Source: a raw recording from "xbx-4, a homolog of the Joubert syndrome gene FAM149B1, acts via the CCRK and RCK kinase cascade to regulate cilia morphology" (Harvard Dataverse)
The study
The deposit holds live time-lapses of GFP-tagged XBX-4 in amphid, phasmid and AWA sensory cilia, in wild type and dyf-18 mutants, with kymographs and particle velocities. DYF-18 is the worm's CCRK kinase. All recordings are included, both those used for kymographs and those filed as not moving or discarded; which group this file belongs to is not stated.

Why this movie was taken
It is one of several dyf-18 mutant recordings of the head, made at the amphid cilia, for comparison with wild type. Grey is GFP::XBX-4 expressed from the xbx-4 promoter (promoter and tag order inferred from the file name); dendrites and tissue autofluorescence may also appear. Single plane, one channel (488 nm), one panel, 512 x 512 px at 0.133 µm per pixel (about 68 µm across). 398 frames, 0.301 s apart, 0 to 119.4 s. No stimulus is recorded; age, immobilisation and body orientation are unknown. Lightly smoothed, fixed contrast with gamma 0.5, so the brightest spots may clip; no bleach, drift or focus correction was applied for this copy. Brightness cannot be compared between movies.

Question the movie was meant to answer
How is GFP::XBX-4 distributed in amphid cilia of a dyf-18 mutant, and does any of the signal move along them during the recording?

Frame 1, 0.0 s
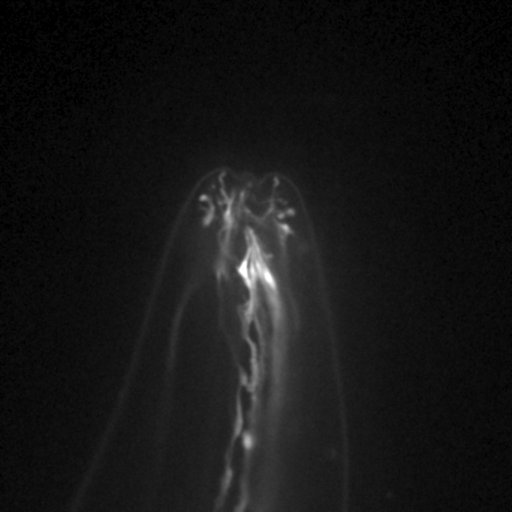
The ciliated sensory neurons of the worm's head send dendrites forward to the nose, where each ends in one or more cilia. In each of the two amphids, several dendrites converge, and most of their cilia run together through a glial channel to sample the outside. Cilia are built and maintained by intraflagellar transport: kinesin-2 motors carry cargo from base to tip and dynein returns it. In other work, the CCRK kinase DYF-18 and its downstream kinase DYF-5 regulate this transport and cilium length. The recording asks where XBX-4 settles without DYF-18, and whether any of it travels.

At the start, GFP::XBX-4 fills a forward-tapering fan about 5–6 µm long, probably an in-focus amphid bundle. The protein is brightest at the rear of the fan, about 13 µm behind the nose tip, which suggests enrichment around the ciliary bases or dendritic endings; thinner strands converge ahead of it. XBX-4 also extends along the irregular, wavy dendrites, one carrying a bright swelling. Bulbous and branched endings near the lips probably belong to other sensory neurons, while the faint body outline is likely autofluorescence. Strand overlap leaves individual cilium lengths uncertain, and one frame cannot reveal transport.

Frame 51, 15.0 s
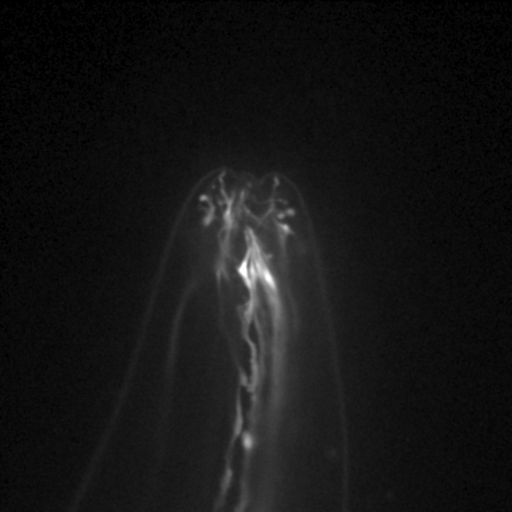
The XBX-4 pattern holds steady over these 15 s while its signal falls by about a tenth. The loss is shared by pools, strands, dendrites and endings, which fits photobleaching rather than protein leaving the cilia. The protein stays concentrated at the rear of the amphid fan, with the same thinner strands running to its tip, so without DYF-18 this pattern is maintained over seconds rather than being a passing wave. A stable pattern does not mean immobile molecules: anchored protein, or balanced entry and exit, would look alike.

Between about 8 and 13 s the elongated dendrites behind the fan brighten slightly and then recover, with almost no sideways motion, so this is probably a small shift in depth. The bright dendritic swelling stays put. Motor-driven dendritic cargo commonly moves at around 1 µm/s in other work and would have gone many micrometres, so this is more likely a local widening of the dendrite or a stalled accumulation.

No XBX-4 particle can be followed along a cilium here. That does not exclude transport: in wild-type worms, IFT trains move at roughly 0.5–1.2 µm/s, crossing much of this fan within a few seconds, and faint ones could be hidden by the bright, overlapping strands.

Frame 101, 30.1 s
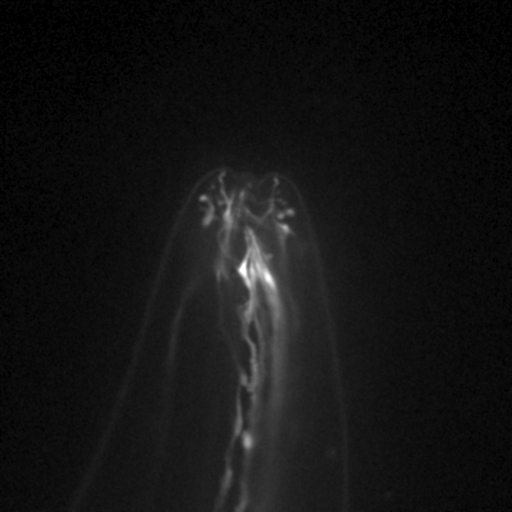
The XBX-4 distribution again shows no clear change, now over 30 s. The protein keeps two separate concentrations at the rear of the amphid fan, an angular one on one side and an elongated one on the other. Both hold their shape and position, which fits pools held in different dendritic endings or groups of ciliary bases better than material passing through. Retention at a membrane or ciliary-base scaffold could do this, as could steady exchange with the dendrite; without a bleaching-recovery test, the two cannot be separated.

The dendritic swelling has still not advanced, strengthening the case for a fixed widening or stalled deposit, and the dendrites keep the same bends. XBX-4 signal has now fallen by about a fifth in every structure alike, which is probably photobleaching, not XBX-4 leaving the cilia. Followed continuously through this interval, no strand of the fan carries a clear track at IFT speed. Very faint cargo on such bright strands would still be hidden, so weak transport without DYF-18 remains possible.

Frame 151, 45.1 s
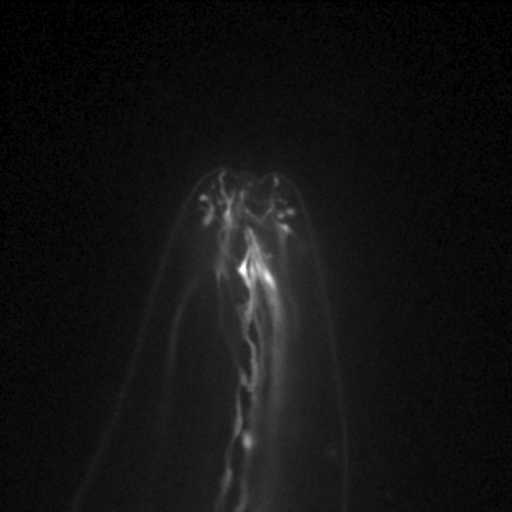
The XBX-4 pools still show no visible rearrangement, now over 45 s. Both concentrations at the rear of the amphid fan keep their shapes, and the thinner strands ahead of them neither lengthen nor fill. The protein's uneven distribution along the bundle is therefore stable without DYF-18. If XBX-4 diffused freely, a small soluble protein would be expected to even out within each ending in seconds, so such persistence probably reflects binding, a membrane or ciliary-gate barrier, or simply thicker endings that hold more protein.

No bright XBX-4 packet can be followed through the fan during this interval, which makes a large, synchronously moving fraction less likely. Small IFT-borne particles remain possible, since overlap with the bright static pool would hide them. The dendritic swelling also remains in place, again fitting a fixed widening or stalled deposit. Without a matching wild-type recording, this stability cannot be attributed to loss of DYF-18.

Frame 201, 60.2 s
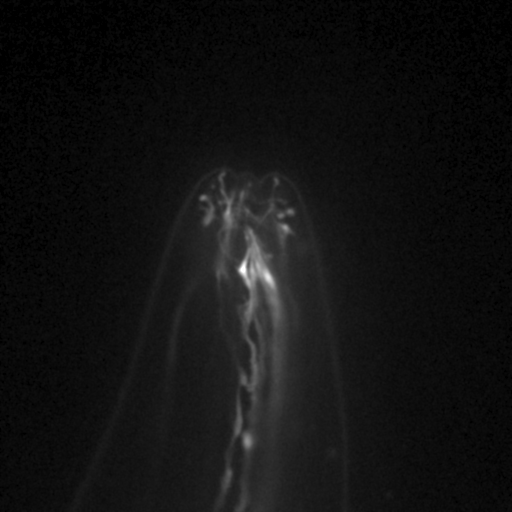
The XBX-4 distribution remains unchanged through 60 s, half of the recording. The protein keeps both concentrations at the rear of the amphid fan, and the thin strands ahead of them neither gain nor lose visible length, so no net redistribution between ciliary bases and cilia is detectable without DYF-18. Any entry by IFT or diffusion must be slow, small or closely matched by exit.

The dendrites behind the elongated pool blur into a broad band, probably because they run out of the focal plane. The two pools may therefore sit at different depths, and their relative brightness should not be read as relative XBX-4 content.

The dendritic swelling has still not moved, and the endings near the lips keep their form. No XBX-4 particle can be followed along a cilium, which again argues against large, bright moving packets but leaves faint transport within the overlapping strands possible.

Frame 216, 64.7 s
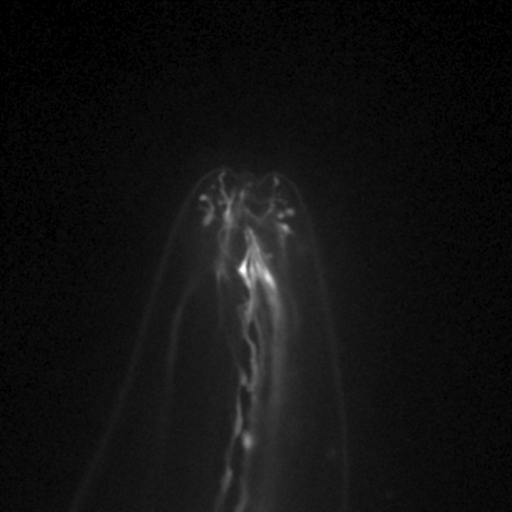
XBX-4 stays where it was, with no visible net movement in these 4.5 s. An IFT train moving at the wild-type speeds given earlier would cover about 2–5 µm in that time, up to most of the fan's length, and would pass through the thinner strands ahead of the pools, where overlap hides least. No distinct XBX-4 packet makes that passage, and neither rear pool sheds or gains a visible spot. The same holds strand by strand since about 13 s: spots only about 5% as bright as the strand itself, passing every few seconds at IFT speed, should have left visible tracks, and none appear in either direction. Regular traffic of a sizeable XBX-4 fraction is therefore unlikely, though fainter or rare particles, and balanced exchange within the pools, cannot be excluded.

The curled and bulbous endings near the lips also keep their form, and the dendritic swelling remains in place. XBX-4 thus looks stable in several types of ending, probably because most of the visible protein is retained or steadily replaced. Whether wild-type neurons would look different remains unknown.

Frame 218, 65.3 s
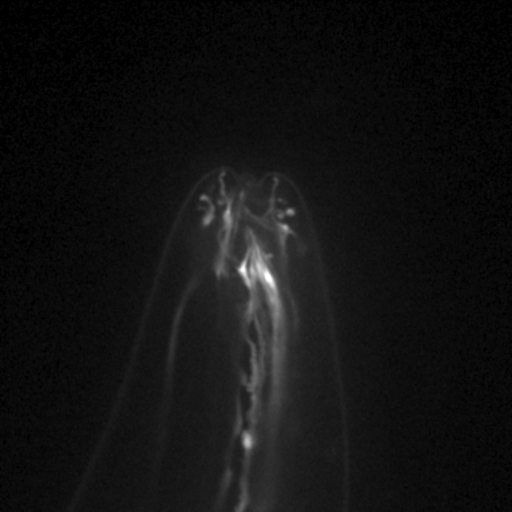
The optical plane now cuts the head at a different depth, so XBX-4 seems to redistribute without any evidence that it moved. Within 0.6 s, the elongated pool and the dendrites behind it sharpen and brighten by about half, and the curved dendrite on the other side of the head and the bundle ahead of it, possibly the opposite amphid, brighten by about a quarter. Several lip endings brighten too. The angular pool dims slightly, and the fan's tip and parts of the wavy dendrites fade by roughly a fifth. Such simultaneous, opposite changes in separate neurons, with almost no sideways displacement, fit a small head movement in depth or a refocus; the frames cannot distinguish these. IFT at the wild-type speeds given earlier would carry cargo less than 1 µm in this time.

This strengthens the earlier inference that the two pools lie at different depths. The dendritic swelling also becomes sharper without advancing, again fitting a fixed structure. Brightness changes across this step should not be read as recruitment or loss of XBX-4, and no moving particle is resolved.

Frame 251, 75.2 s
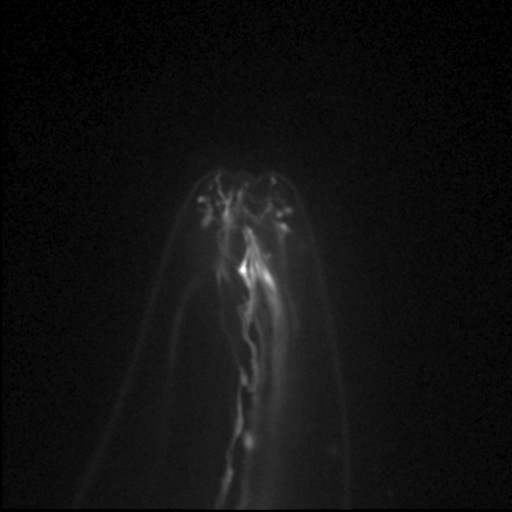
The head returns to nearly its earlier depth, so the apparent XBX-4 changes largely reverse. The shifted plane holds for almost 3 s and is then undone within about 1 s, by 69 s: the angular pool, the fan's tip and the wavy dendrites recover, while the elongated pool and curved dendrite fall back. This reversal supports the depth explanation over XBX-4 recruitment or loss. A held step with a quick return could be a brief dorsoventral or rolling movement of the head, or a refocus.

The worm itself then moves. From about 69.5 to 71.3 s the lip endings swing about 0.4 µm to one side, while the fan hardly shifts and the wavy dendrites move slightly the other way; the nose has only partly returned by 75 s. Endings moving relative to one another cannot come from the stage, so this is probably a weak contraction of head muscle.

The dendritic swelling fades without advancing, while the wavy dendrite beside it becomes crisp. The swelling therefore probably belongs to a separate process at another depth. The faint process behind the opposite bundle is visible again, an existing dendrite returning to focus rather than new growth.

The amphid fan's tip looks sharper, but this is not evidence of cilium elongation. No XBX-4 particle can be traced along the strands, and the changing depth and position make this interval a weak test of IFT.

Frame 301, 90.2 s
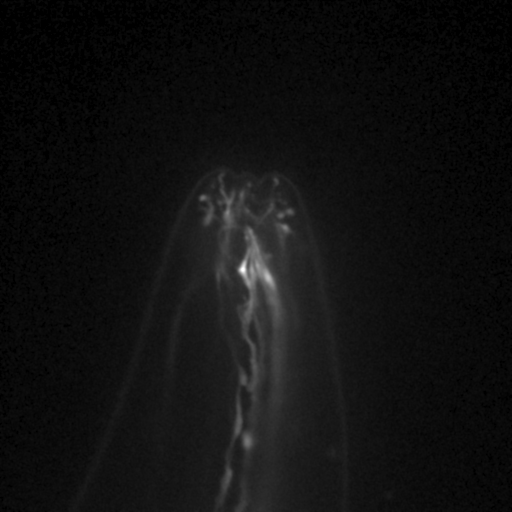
XBX-4 again holds a steady pattern as the head settles. The nose finishes swinging back by about 77 s, and later twitches move the endings by only about 0.1 µm. Over these 15 s the angular and elongated pools stay at the rear of the amphid fan, and the strands ahead of them neither visibly lengthen nor fill. The same arrangement has survived both the depth disturbance and the sideways movement, which fits XBX-4 being retained at fixed sites in the endings, or continually replaced there, without DYF-18.

The wavy dendrites keep their bends, and the adjacent swelling has not advanced. The V-shaped process between the lip endings becomes slightly clearer, probably through a small residual depth change rather than growth or XBX-4 recruitment. The dimming elsewhere fits bleaching or focus better than a coordinated loss of protein.

With depth nearly constant, this interval tests redistribution better than the last one, and none is detectable. No XBX-4 particle can be followed along a cilium, but faint IFT cargo within the overlapping strands remains possible.

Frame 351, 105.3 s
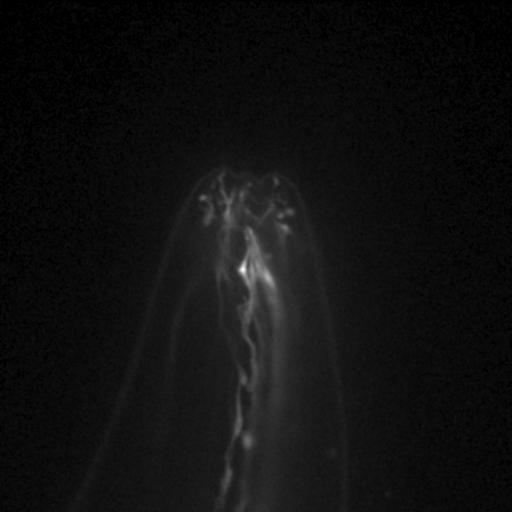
XBX-4 remains in the same pattern, with no net redistribution visible over these 15 s. The angular and elongated pools keep their places at the rear of the amphid fan, and the strands ahead neither lengthen nor fill. More than 30 s after the depth disturbance reversed, the protein still occupies the same sites, so without DYF-18 its steady distribution probably reflects retention or balanced replacement.

The thin dendrite behind the opposite bundle becomes slightly crisper and can be followed back toward the wavy dendrites, while the elongated pool softens a little. These opposite changes fit slight residual drift in depth, with some bleaching, better than XBX-4 moving between neurons. Whether this dendrite meets the wavy ones or only crosses them at another depth is unclear.

The dendritic swelling has not advanced. With the head almost still, no track at IFT speed appears along the strands of the fan or the opposite bundle. As before the disturbance, spots about 5% as bright as the strand and passing every few seconds should have shown, so only fainter or rarer XBX-4 cargo remains possible.

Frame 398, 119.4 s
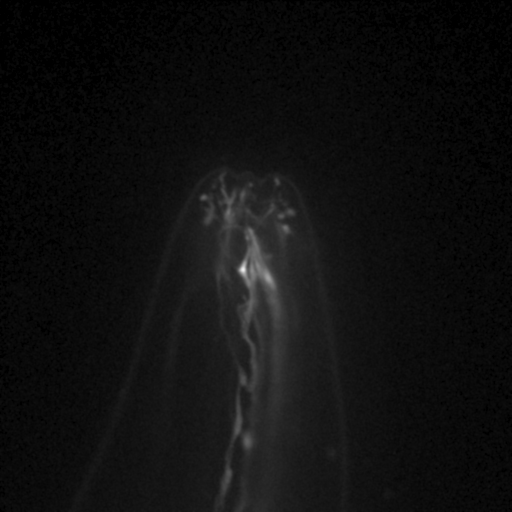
XBX-4 ends the recording in the pattern it began with: over these last 14 s the angular and elongated pools hold their places at the rear of the amphid fan, and the strands ahead of them neither lengthen nor fill. The worm moves once more: at about 111.5 to 112.5 s the lip endings swing roughly 0.3 µm, opposite to the earlier swing, while the fan stays almost still, and most of this is undone by about 117 s. The pattern survives it. The faint dendrite behind the opposite bundle and the curved dendrite beside it fade slightly while keeping their courses, which fits bleaching or a small depth change better than loss of XBX-4.

Across two minutes, apart from these movements and a loss of more than half the signal, probably mostly bleaching, this dyf-18 mutant shows a stable XBX-4 distribution concentrated near the probable ciliary bases or dendritic endings. Retention there, or entry balanced by exit, would explain it. The dendritic swelling never advances, so it is probably a fixed widening or stalled deposit.

No XBX-4 packet can be followed along a cilium, either from view to view or continuously along single strands. Very faint or rare cargo is not excluded, and any effect of losing DYF-18 needs a matched wild-type comparison.

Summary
Amphid sensory neurons send dendrites to the nose, where they form cilia that are built and maintained by intraflagellar transport (IFT). In other work, DYF-18 kinase acts through DYF-5 to restrain cilium length, and its loss elongates cilia (PMC9391949). In this dyf-18 mutant, GFP::XBX-4 is concentrated at the rear of a 5–6 µm amphid fan, probably around ciliary bases or dendritic endings, with weaker protein in the strands ahead. It also occupies dendrites and other endings near the lips.

From 0 to 64.7 s, two rear pools, one angular and one elongated, keep their places. At 65 s a change in depth sharpens some neurons and dims others; it holds for almost 3 s and reverses within about 1 s, by 69 s, so it reflects head movement or refocusing rather than XBX-4 redistribution. The lip endings then swing about 0.4 µm sideways relative to the fan (from 69.5 s), and about 0.3 µm the other way near 112 s, probably weak head-muscle movements. The pattern persists to 119.4 s while the signal in the pools, strands and wavy dendrites falls to about 33–42% of its start, probably mostly bleaching. Stable binding, a diffusion barrier, thicker endings or balanced exchange could all maintain the pattern. A bright dendritic swelling never advances.

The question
The movie answers the question in part. The distribution is clear throughout: XBX-4 is enriched at the rear of the amphid fan, weaker in the strands ahead, and present in dendrites and endings near the lips. Assigning the rear pools to ciliary bases is an inference, because no base marker is present.

No signal could be followed along a cilium, even when the fan's strands and the opposite bundle were followed frame by frame during the steady periods (about 13–64 s and 79–110 s). Spots about 5% as bright as the strand, passing every few seconds at IFT speed, should have been detected, so regular traffic of a sizeable XBX-4 fraction is unlikely. Fainter, rarer or finely spread cargo, and balanced exchange, remain possible. Nothing here can be attributed to DYF-18 loss without matched wild-type recordings; the two wild-type examples looked at differ in head orientation and drift in depth or position, so they do not settle it.

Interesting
1. Some dendrites behind the amphid are wavy and uneven, while others look smoother. This could mean slack from head compression or posture, ageing, or a dendrite defect; the smoother ones may simply be out of focus. The waviness is clear, its cause is not. Z-stacks of age-matched wild type, mutants and rescued worms, with a separate dendrite marker, would test it.

2. The fixed dendritic swelling holds XBX-4 for two minutes, apart from focus changes. It could be a local widening or a stalled deposit. I am confident it does not advance, but not about its nature. A membrane or soluble-volume marker would distinguish extra volume from XBX-4 enrichment, and bleaching-recovery would measure exchange.

3. The two rear pools differ in shape and in depth, since one brightens by half while the other dims during the depth change, so they may belong to different neuron types or groups of bases. Confidence is good that they are separate and low on identity. Cell-specific markers plus a transition-zone marker, imaged in three dimensions, would identify them.

